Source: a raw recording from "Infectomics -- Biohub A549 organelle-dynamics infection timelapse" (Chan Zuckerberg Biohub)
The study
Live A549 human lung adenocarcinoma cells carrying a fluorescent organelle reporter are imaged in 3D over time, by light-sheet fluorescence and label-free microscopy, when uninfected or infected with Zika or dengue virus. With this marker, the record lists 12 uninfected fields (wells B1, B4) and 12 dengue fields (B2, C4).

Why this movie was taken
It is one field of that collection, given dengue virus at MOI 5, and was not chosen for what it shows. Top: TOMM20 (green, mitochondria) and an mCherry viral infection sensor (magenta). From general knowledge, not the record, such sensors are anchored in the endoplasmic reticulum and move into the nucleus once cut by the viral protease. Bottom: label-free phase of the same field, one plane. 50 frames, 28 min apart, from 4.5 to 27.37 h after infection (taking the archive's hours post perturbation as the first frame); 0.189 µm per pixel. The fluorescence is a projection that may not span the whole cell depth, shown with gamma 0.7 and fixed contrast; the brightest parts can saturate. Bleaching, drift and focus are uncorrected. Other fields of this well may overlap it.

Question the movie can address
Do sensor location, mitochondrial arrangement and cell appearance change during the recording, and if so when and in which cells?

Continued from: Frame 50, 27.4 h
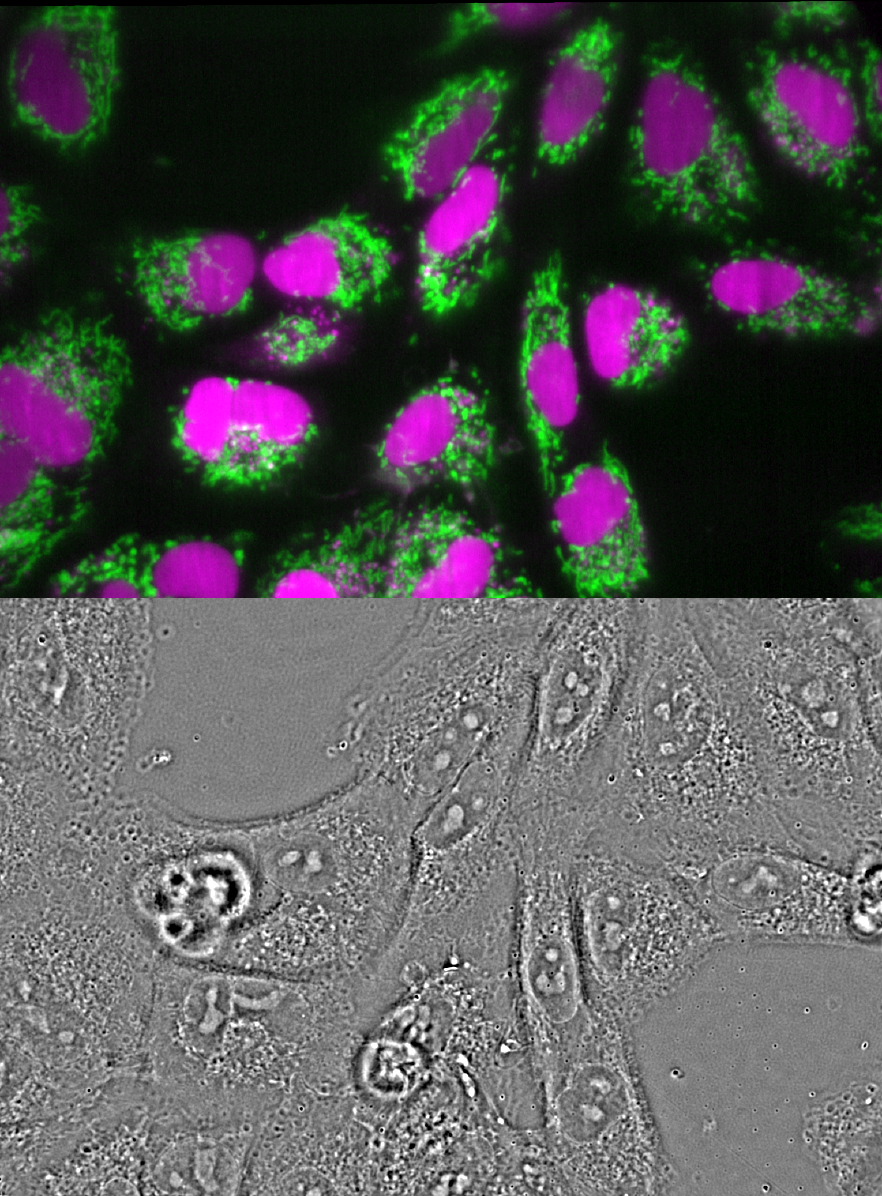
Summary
A549 cells carry an mCherry sensor expected to sit on the ER until viral protease frees it to enter the nucleus, while TOMM20 reports the mitochondria. At 4.5 h mCherry outlines nuclei and marks puncta, as in uninfected cells. Nuclear mCherry begins to climb at about 8–9 h in a few cells, has risen two- to fourfold in them by 10.1 h, spreads by 14–15 h, and reaches almost every nucleus, unequally, by 20–27 h. The ER-like haze and nuclear rims fade as nuclei fill.

Cells keep migrating and dividing until about 17 h, including the earliest responders. In bright cells mCherry disperses at mitotic rounding and returns to both daughter nuclei within about one or two frames, as expected for a soluble pool that is re-imported. Mitochondria scatter as short pieces in mitosis, then regather beside the nucleus. One division, at 8.2 h, fails: one product keeps two nuclei, the other none. No division is seen after 17.1 h.

A left-edge cell dies from 16.6 h and a spindle-shaped cell from 22.7 h, each blebbing, collapsing its mitochondria and losing nuclear mCherry. A third corpse appears at the right border. Most cells remain spread, motile and rich in mitochondria at 27.4 h.

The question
Sensor location clearly changes: compare 4.5 h with 10.1, 14.3 and 20.4 h. The edge cell, the cell below the centre, the elongated upper cell and the right-edge cell lead; the central cell's daughters and the lower-left cells lag. In two uninfected fields nuclei stay at their starting level to 27 h, while here the typical nucleus ends about eight times brighter than it began, so the release goes with dengue exposure and not with basal cleavage or reporter build-up. The onset matches a similar ER-anchored dengue reporter, which entered nuclei from about 8 h and reached half its maximum at about 14 h, with no rise in mock-infected cells [PMC9640912]. The movie does not identify the protease or stain virus, so infection of any one cell is inferred.

Mitochondria reposition throughout, but interphase networks show no sustained fragmentation by eye and look no more fragmented than in uninfected cells; the marked changes accompany mitosis (14.3 h) or death (16.6–18.0 and 22.7–24.1 h). Subtler changes remain possible, since dengue protease can cut mitofusins and impair fusion in A549 cells [PMC4696832]. Cell appearance changes through migration, division and death. The two uninfected fields show no corpses and keep dividing to the end, whereas two other dengue fields also lose several cells from about 19–20 h. Late death is therefore probably viral. The pause in division is only suggestive, because few cells are in view.

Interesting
1. The division at 8.2 h leaves a binucleate cell beside an enucleate one, and both survive to 27.4 h. The paired nuclei become the brightest in the sheet, while the enucleate cell keeps its diffuse mCherry in the cytoplasm, a natural test that the bright signal depends on nuclear import. Confidence is high for both nuclear states. Failed segregation need not be viral, as uninfected cells here can also be multinucleate. A DNA stain would confirm it.

2. Sister cells resume similar sensor states after mitosis, suggesting inheritance of the free pool, and perhaps of infection. Confidence is fairly high for re-import, moderate for inheritance. Measuring total and nuclear mCherry in tracked sisters, with protease inhibitor and viral RNA or NS3 staining, would separate inherited from new cleavage.

3. Corpses become ringed bodies against living neighbours, which may be engulfing them. If infected, they might carry viral material across. Confidence is low, since adhesion looks similar. A membrane label, an acid-sensitive corpse dye and phosphatidylserine blocking would test uptake; viral RNA staining would test transfer.

